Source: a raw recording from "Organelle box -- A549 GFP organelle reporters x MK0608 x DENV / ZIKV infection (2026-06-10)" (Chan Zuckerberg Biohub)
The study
Live A549 human lung adenocarcinoma cells carrying a GFP organelle marker and an mCherry virus reporter are filmed with or without dengue or Zika infection, and with MK-0608, an inhibitor of viral genome replication, or its solvent DMSO.

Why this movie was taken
It is one field of the uninfected, DMSO (vehicle) well 011, a control to compare with dengue-infected and MK-0608-treated wells that have the same marker. Top left: GFP-SEC61B (endoplasmic reticulum), maximum projection that may not span the whole cell depth. Top right: label-free phase, one plane. Bottom left: mCherry reporter pAL40, a dengue infection sensor; from general knowledge, such sensors are anchored in the endoplasmic reticulum and move into the nucleus once cut by the viral protease. Bottom right: merge, GFP green, mCherry magenta. Spinning-disk confocal, 0.352 µm per pixel. Only 4 frames, 0, 6, 12 and 18 h after the first, so cells can move, divide or detach unseen between them. Fluorescence is reduced in size and shown at gamma 0.7 with fixed contrast; the brightest parts can saturate. Bleaching, drift and focus are not corrected.

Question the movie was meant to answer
Without virus or drug, how do the cells, the endoplasmic reticulum marker and the sensor's location and brightness look over 18 h, and does anything change?

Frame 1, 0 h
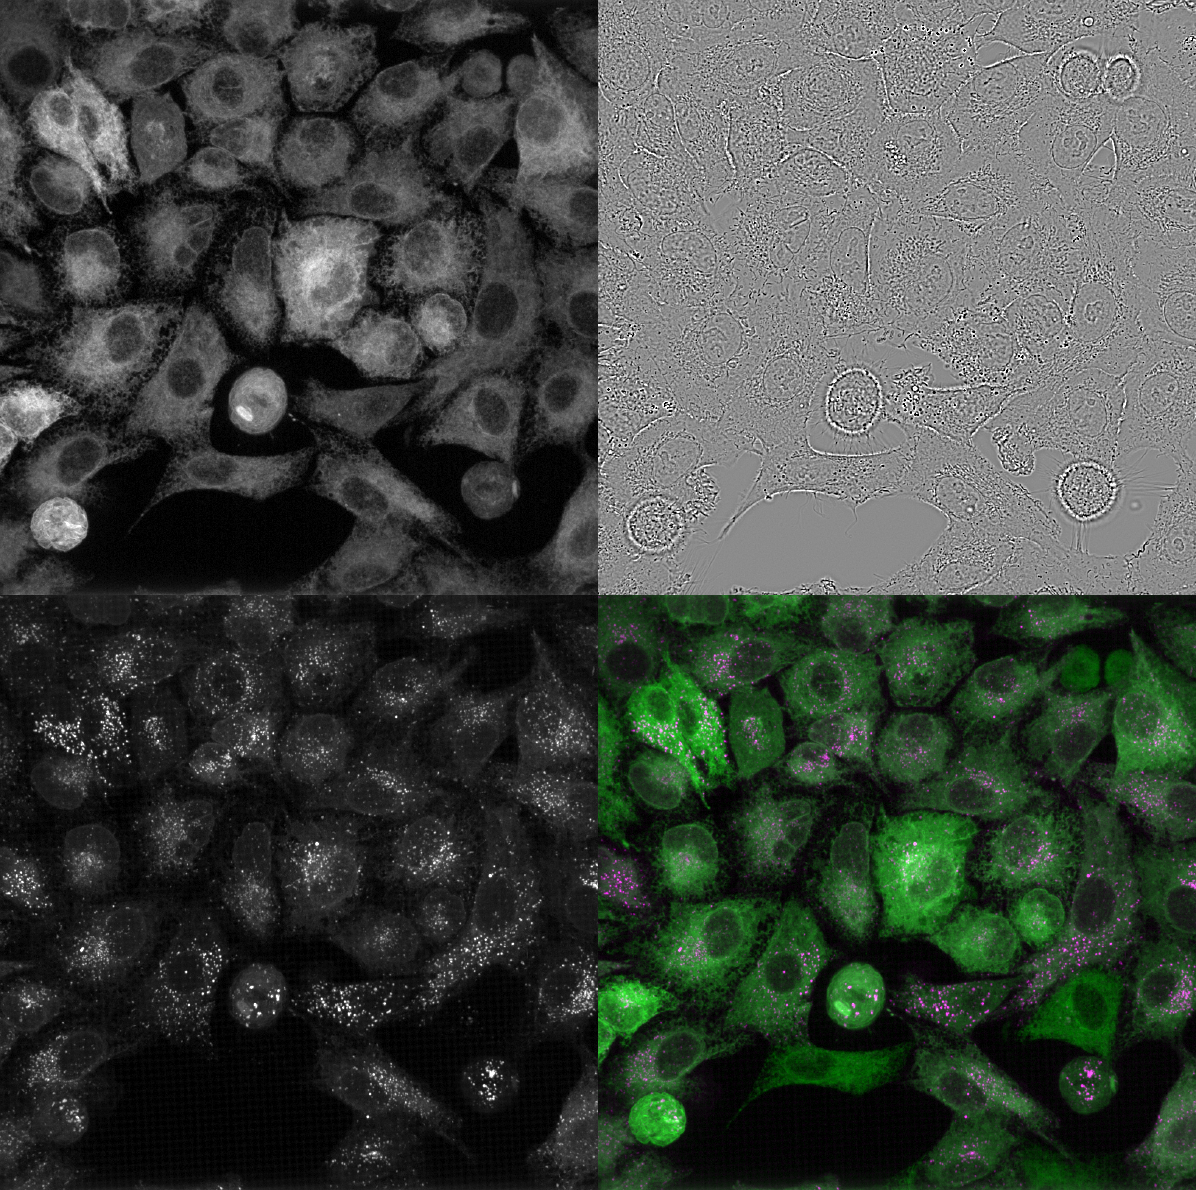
These A549 cells are an adherent lung adenocarcinoma line, and their endoplasmic reticulum (ER) is the compartment dengue would remodel to replicate. SEC61B, a subunit of the translocon that feeds new proteins into the ER, marks that membrane. The sensor should stay tethered there unless viral protease cuts it and frees mCherry to enter the nucleus. With neither virus nor drug, this well tests how far ER shape and sensor location drift on their own.

The ER now looks ordinary: SEC61B outlines the nuclear envelope, is dense around the nucleus and thins into a lacy peripheral network, leaving nuclei dark. Its level differs several-fold between neighbours, as expected of uneven expression. The sensor is not concentrated in the nuclei of the spread cells; it gives a faint ER and nuclear-rim haze plus many bright cytoplasmic puncta, often beside the nucleus. These are probably lysosomes, where mCherry resists degradation, though aggregates are possible. A few SEC61B-positive cells bordering the gaps show almost no sensor, so they could not report infection.

The layer is nearly confluent with open gaps. Several cells are rounded; one keeps fine retraction fibres, which suits mitotic rounding, but without visible chromosomes detachment or death remains possible.

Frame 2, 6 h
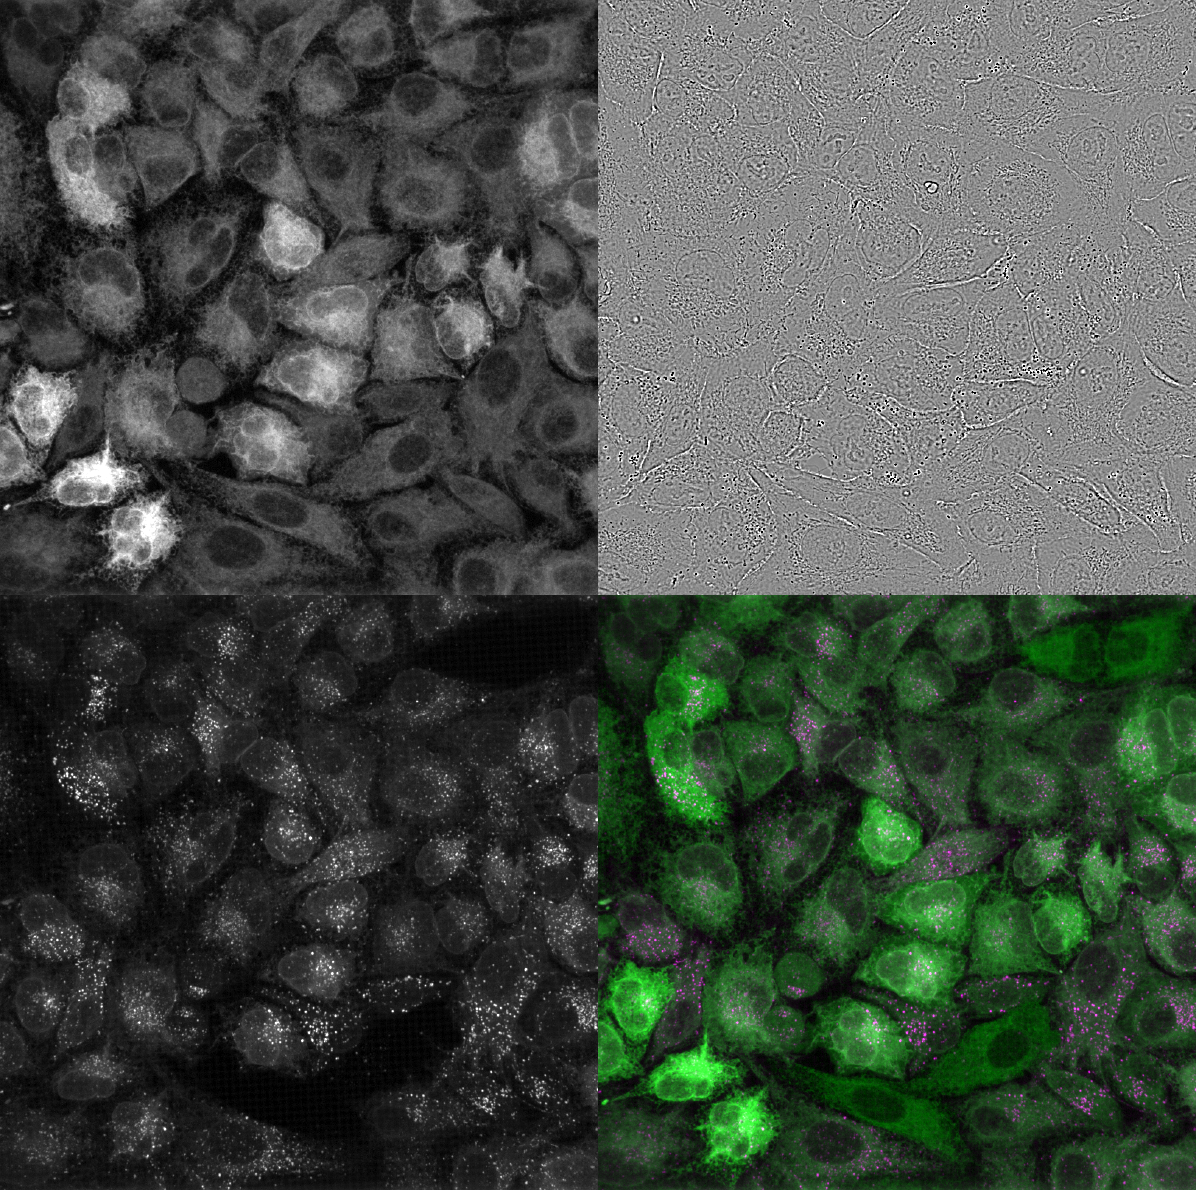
The uninfected cells have divided and spread into a nearly continuous sheet, closing gaps that covered up to 9% of the field. The clearest case is the touching round pair at the upper edge. Two flat, adjacent cells with clear nuclei now lie there, and like the pair they almost lack sensor, so they are most likely daughters that respread after mitosis and share the parent's missing sensor. Near the centre-left, two smooth round neighbours may be a newer division. The earlier rounded cells are no longer round, which favours mitosis over death, though detachment between frames cannot be excluded.

Several compact cells now have very bright SEC61B, spiky edges and lobed or multiple nuclei. The two brightest lie side by side at lower left, next to where a SEC61B-bright rounded cell stood at 0 h. They are probably its daughters, with inherited high expression and ER still stacked in cells that have not fully respread; their lobed nuclei could reflect an abnormal mitosis. Such ER variation therefore occurs without virus or drug.

The sensor remains in cytoplasmic puncta and faint rims, with no nuclear accumulation, so there is no sign of cleavage.

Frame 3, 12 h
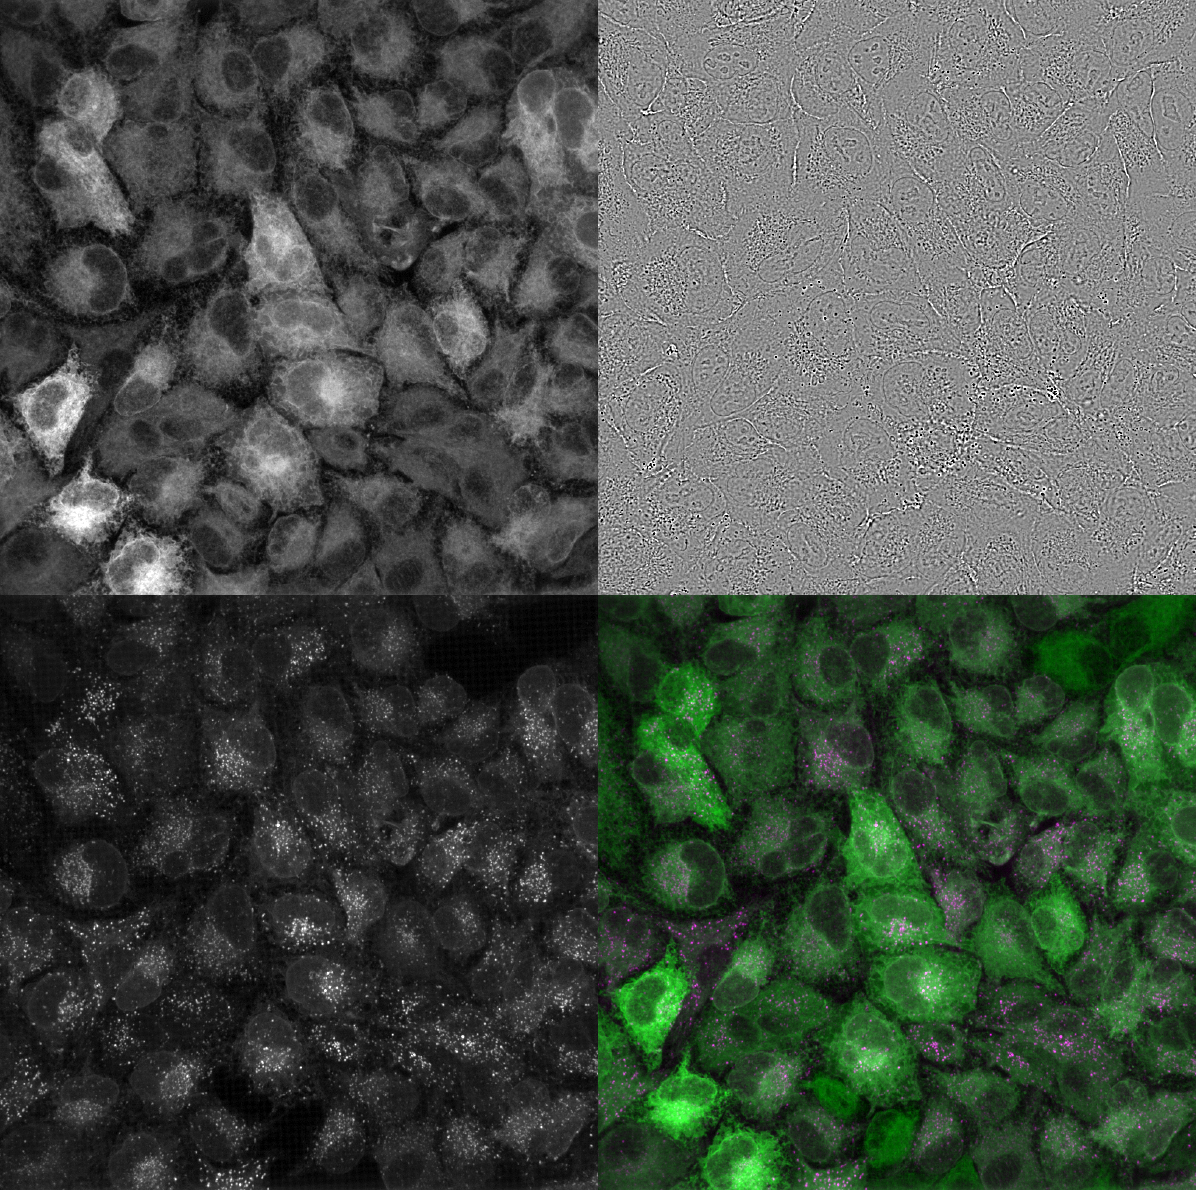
The uninfected sheet keeps growing more crowded. More nuclei fit in the field, many cells are smaller, and the long sensor-poor cells near the lower gap have given way to compact ones, perhaps their daughters, as sensor-positive neighbours close in. The sensor-poor pair at the upper edge is still there, so the missing signal persists. The two smooth round cells near the centre-left are gone and flat cells with clear nuclei lie there, consistent with respreading after division, although migration could have rearranged them.

One compact, SEC61B-bright cell near the centre has spread into a wedge about half again as large, and its ER signal has dimmed slightly while its lobed nucleus remains. Part of its brightness was therefore probably ER stacked in a thick cell. Two spiky cells at lower left stay among the brightest although they have enlarged by about a fifth, so high expression with slow flattening fits them better than brief post-mitotic rounding. One cell right of centre has lost its smooth nuclear outline and has a jagged dark core crossed by bright membrane streaks. Mitosis is a good candidate, because ER is cleared from the spindle region (shown with GFP-SEC61B in other human cells, PMC9066052), but a vacuole, engulfment or early death remains possible.

Sensor puncta often cluster beside the nucleus with dense ER; nuclei remain dim, so cleavage is still not evident.

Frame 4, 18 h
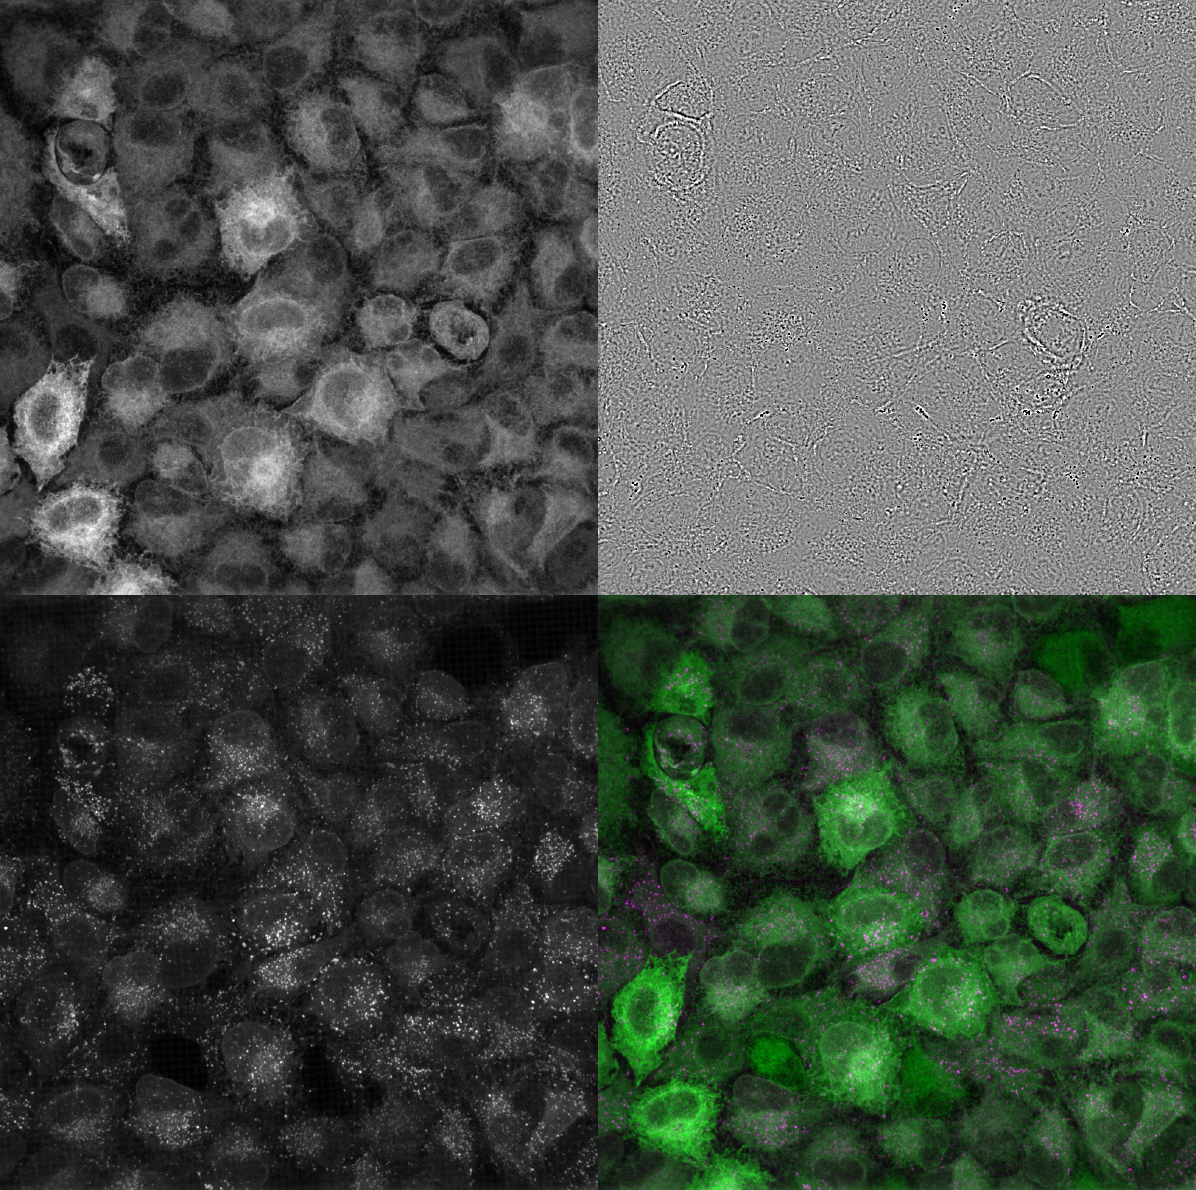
The uninfected cells are still cycling. The SEC61B-bright cell right of centre, flat with a clear nucleus at 12 h, is most likely the one now rounded there. Its smooth nuclear outline has given way to a jagged dark core inside a thick ER ring, as expected in mitosis, when ER is excluded from chromosomes and spindle, though chromosomes are unlabelled. A dimmer round cell at upper left has the same rounded edge and ragged core, so it is probably mitotic too. A SEC61B-bright neighbour curves around it, and engulfment or death is not excluded.

The hollow cell from 12 h has given way to flat cells without obvious debris, consistent with a completed division. The lobed-nucleus wedge has become broader and rounder, but its area and mean ER signal have hardly changed. The two bright cells at lower left have kept enlarging, to about 550 µm², and their ER has dimmed, which better supports a link between flattening and lower ER signal.

Sensor puncta remain cytoplasmic, and faint nuclear haze may be overlying ER in projection. The brightest puncta are about 30% dimmer than at 0 h, although the sensor signal averaged over the field is higher. Sensor-poor cells persist. Over 18 h, ER shape and brightness vary considerably, but no clear nuclear accumulation of sensor appears.

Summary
The A549 cells keep dividing and spread from a gapped layer into a crowded sheet, with no virus to remodel their endoplasmic reticulum (ER). SEC61B marks the ER membrane. The sensor should stay tethered to it until viral protease releases mCherry toward the nucleus, as in a similar ER-anchored reporter (PMC9640912).

At 0 h several cells are rounded beside open gaps. By 6 h flat cells have replaced them and the gaps are closed. The sensor-poor round pair at the upper edge has most likely become two spread daughters, still there at 18 h. By 12 h cells are smaller and more crowded, and one with a jagged dark core may be in mitosis. At 18 h two rounded cells with jagged cores are probably mitotic.

SEC61B keeps outlining nuclei and filling a lacy periphery, but its brightness differs strongly between cells and falls as some flatten. The sensor stays mostly in cytoplasmic puncta, probably lysosomes, where mCherry can persist (PMC3931630), plus faint nuclear rims. Matches between frames are inferred across 6 h gaps.

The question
Partly answered. All four frames show a continuous ER network and no clear sensor accumulation in nuclei, so this field gives no evidence of cleavage without virus or drug. The contrast is real: in a dengue-infected, DMSO-treated field of the same experiment, sensor fills some nuclei at 6 h and most by 12 to 18 h. Density clearly changes: gaps of up to 9% of the field close between 0 and 6 h and crowding continues to 18 h. ER brightness varies too, with very bright cells in every frame, so bright ER alone would not indicate infection. The brightest puncta dim by about 30% over 18 h while the field's average sensor signal rises. Bleaching, focus, dilution by division or redistribution could cause this. Sensor-poor cells in every frame cannot report. Faint nuclear haze remains ambiguous in projection, and one field cannot describe the whole well.

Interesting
Sensor-poor cells recur in every frame, often as neighbours. They could be clones that lost or silenced the reporter and would be missed as infected. Their presence is fairly certain, their ancestry less so. Frequent imaging, sorting and measurement of reporter DNA and RNA would test this.

Some cells have lobed or multiple nuclei, including one left of centre with three similar nuclear lobes in all four frames, so it probably did not divide in 18 h. Failed cytokinesis or chromosome missegregation in this cancer line could explain them. I am fairly confident of the shapes but not of the cause. A DNA label with lineage tracking would show their origin.

At 18 h a SEC61B-bright cell at upper left curves around a round cell with a ragged core. A neighbour squeezed by mitotic rounding is the likelier reading, because the core resembles that of the other rounded cell, but cell engulfment is possible. Confidence is low to moderate. Confocal stacks with membrane, DNA and lysosome dyes, taken every few minutes, would separate these from death.

